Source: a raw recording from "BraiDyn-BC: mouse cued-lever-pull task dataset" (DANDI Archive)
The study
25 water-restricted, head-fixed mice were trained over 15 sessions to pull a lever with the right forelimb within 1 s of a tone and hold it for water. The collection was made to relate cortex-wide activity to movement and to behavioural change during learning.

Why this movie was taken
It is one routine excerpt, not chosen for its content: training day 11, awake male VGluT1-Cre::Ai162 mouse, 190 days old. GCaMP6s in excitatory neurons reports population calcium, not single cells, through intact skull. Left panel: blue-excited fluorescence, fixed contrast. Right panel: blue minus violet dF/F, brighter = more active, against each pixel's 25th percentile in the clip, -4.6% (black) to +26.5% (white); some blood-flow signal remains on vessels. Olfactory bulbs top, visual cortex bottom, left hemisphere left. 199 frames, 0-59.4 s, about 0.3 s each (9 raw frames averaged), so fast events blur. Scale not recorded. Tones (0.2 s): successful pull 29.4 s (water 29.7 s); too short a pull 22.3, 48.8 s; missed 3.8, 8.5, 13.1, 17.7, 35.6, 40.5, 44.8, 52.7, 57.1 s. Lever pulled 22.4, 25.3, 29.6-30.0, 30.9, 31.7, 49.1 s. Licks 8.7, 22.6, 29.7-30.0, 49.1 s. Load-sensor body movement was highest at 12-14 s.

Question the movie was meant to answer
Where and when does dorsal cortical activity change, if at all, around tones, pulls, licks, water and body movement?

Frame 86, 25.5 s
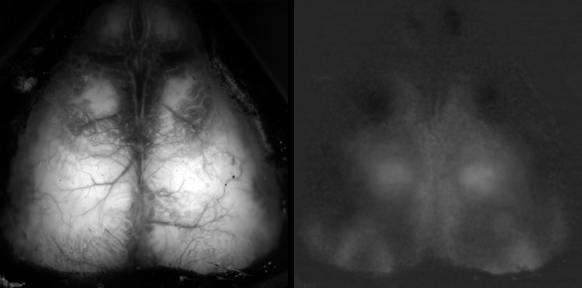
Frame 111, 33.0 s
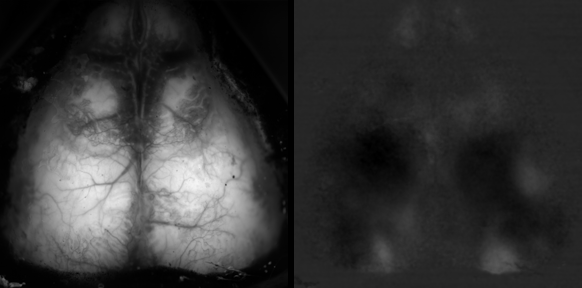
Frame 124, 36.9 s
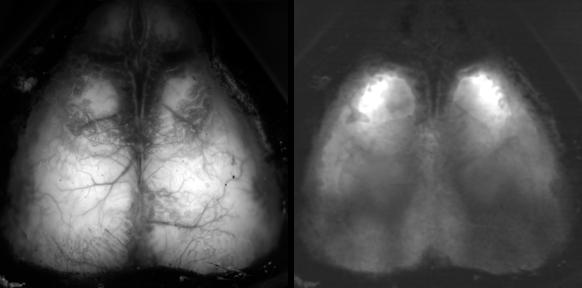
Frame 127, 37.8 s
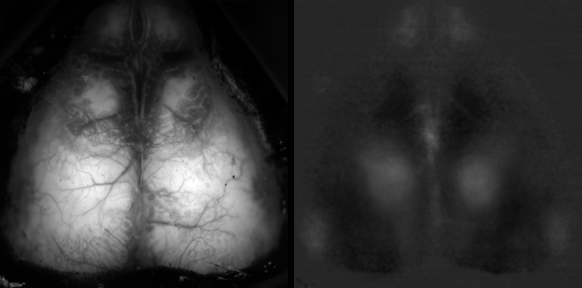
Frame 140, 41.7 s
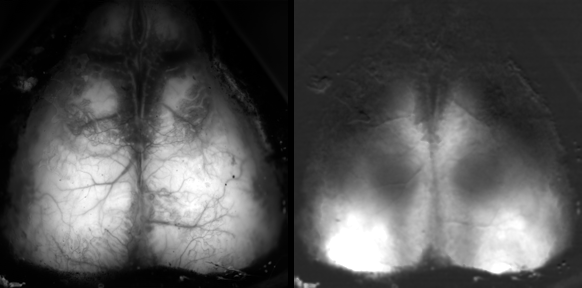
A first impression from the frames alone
All three tones that were answered by a pull arrive shortly after visual-cortex activity. Seen: visual cortex is active at 21.6-21.9 s before the 22.3 s tone, at 27.9-28.8 s before the 29.4 s tone, and at 48.3 s before the 48.8 s tone. Before several missed tones it is low (3.3, 35.4, 44.1 s, and 17.4 s on the left). Exceptions exist: visual cortex is raised before the missed 13.1 and 52.7 s tones. In the three answered cases somatosensory cortex is not in its high state. Inference: a posterior, body-quiet state might favour detecting or acting on the tone, so the pre-tone state could predict outcome better than the tone response does. This is a post hoc pattern with three answered tones.

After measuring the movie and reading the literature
Visual-cortex activity before answered tones: coincidence, not predictor
In this one-minute clip all three tones the mouse answered followed raised visual-cortex activity, but the same rule caught none of nine answered tones in two other clips (one of them the same mouse three days earlier), so it is best read as a chance pattern.

What the claim needs and lacks: whole sessions, pupil and cross-validation across mice, none available here. The test that could be run, repetition in other clips, came out against it.

The mouse heard twelve tones in this minute and pulled after three. Visual dF/F over the last two whole frames before the tone was 13.8, 5.8 and 11.1% for the answered tones, against -3.7 to 5.4% for the nine missed ones. The rise is in blue fluorescence alone, the image moved by at most 0.04 px, and moving the regions does not remove it.

The rest of the description fares worse. Retrosplenial cortex does not separate outcomes. Somatosensory cortex was highest of all twelve before the answered 48.8 s tone. Body movement was low before most missed tones too. A visual burst as large as any before an answered tone came 0.9 s before the missed 17.7 s tone. Of five brief bursts, two shortly preceded answered tones; the third answered tone rests on a value at the 62nd percentile of the clip.

For that one region and window p is 0.009, but over the regions and windows a reader could have noticed, 16% of relabellings give an equally perfect split.

A rule set on this clip (visual activity at or above the 60th percentile) catches 3 of 3 answered and 0 of 9 missed tones here. In the same mouse three days earlier it catches 0 of 6 answered and 4 of 8 missed; in a second mouse, 0 of 3 and 1 of 7. The day-8 clip can show outcome effects: somatosensory activity after the tone separates answered from missed (AUC 0.93). The second mouse lacks that control.

Some results lean against pure chance. Day 8 shows an opposite tendency, nominally significant for left visual cortex (p 0.029), a quieter body before answered tones, and one nominal phase difference (p 0.030 of nine tests). These could reflect another pre-tone state, but not the one proposed.

Each frame averages nine raw frames (0.3 s) and dF/F is taken against this clip's own baseline. That can blur when a peak occurred, and a half-frame shift lowers AUC to 0.93; it would not create the rise. Choosing a one-minute excerpt with three answered tones could well create the split.

I found no comparison of pre-tone activity by outcome in the source passages read. Nearest in print is a preprint, abstract only, in which the phase of spontaneous activity at cue time predicts lever pulls; another widefield study found mean fluorescence slightly lower before choices.

Seen: a narrow split in one clip that does not repeat in two. Inferred: coincidence, about 85%. Cause is untested.

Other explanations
1. Raised visual activity before a tone favours a response in general (about 3%). For: 3/3 against 0/9 in the main clip. Against: 0/9 answered tones elsewhere; pooled over four clips -0.05 z, p 0.83.
2. A session-specific link on a low-engagement day (42 of 339 tones rewarded, against 93 of 182 on day 8): about 5%. Invoked only after the reversal. Decisive test, the whole session with pupil, could not be run.
3. Other pre-tone states, able to coexist with chance for the visual claim. (a) Phase of spontaneous activity: a crude test (angle in pairs of the first three spatial components, last frame before the tone) gave p 0.030 in one of three pairs on day 8, 0.051 and 0.066 in two pairs in the main clip, and nothing in the other mouse; nine tests, uncorrected, so not established. (b) Body quiet: on day 8 the last complete 2 s load-sensor bin was 0.1-0.2 before all 6 answered tones and 0.1-1.9 before 8 missed ones. This leans towards the quiet half of the first reader's idea, but not towards high visual activity. (c) Lower retrosplenial activity 1.2-1.8 s before answered tones on day 8, AUC 0.06, p 0.005; 0.74 in the main clip, 0.43 in the other mouse; one of many windows.
4. Motion, blood-flow or display artefact as the source of the visual rise (2%). Against: blue-only agreement and tiny shifts. Faint relief at bone edges in frame 73 shows slight movement.
5. Aberrant bursts of GCaMP lines as the origin of the brief peaks: open. Published events favour anterolateral cortex and were absent in Slc17a7-Cre;Ai95; Ai162 not found in the passages read; 0.3 s averaging prevents a width test.

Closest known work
PMC13738511 / PMC13746218 (opened; abstract only), nearest: in mouse cortex-wide calcium imaging, the phase of a spontaneous rotational mode when a randomly timed cue arrives predicts whether the lever is pulled. Same: ongoing activity before a cue versus pull. Differs: a distributed phase, not raised visual cortex; dataset not named in the abstract.
PMC7758730 (opened at keywords): widefield imaging, visual and auditory tasks; choice trials are preceded by less 3-6 Hz power globally, and mean baseline fluorescence is slightly LOWER before choices. Opposite sign for the mean.
PMC9671502 (opened at keywords): self-initiated lever pulls decoded seconds ahead; limb somatosensory cortex most informative, visual cortex latest. No cue.
PMC10241512 (opened at keywords): elevated, desynchronized auditory cortex before the stimulus helps accuracy only after errors.
PMC5604087 (opened at keywords): aberrant bursts in GCaMP6 lines; bears only on the brief peaks.
Left as new: nothing established; only the visual-specific, one-session split, which does not repeat.

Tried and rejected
Windows of 1-4 frames and earlier; half-frame timing shift; left, right and bilateral visual, retrosplenial, somatosensory, motor and olfactory regions plus contrasts; max-statistic relabelling; circular shifts; ROI jitter; bootstrap; pooling; transfer of a fixed rule between clips; crude phase test; uncued pulls (main: 2nd, 88th, 81st percentile; other mouse mixed, 12th-94th); burst detection in six movies (5 main, 3 day 8, 4 rest, 0 in three other mice). Positive control on post-tone somatosensory response worked on day 8 only (AUC 0.63 in main, 0.50 in the other mouse), so the other mouse's null is weaker evidence. Not run: whole sessions, pupil, cross-validation across sessions (data not available here).

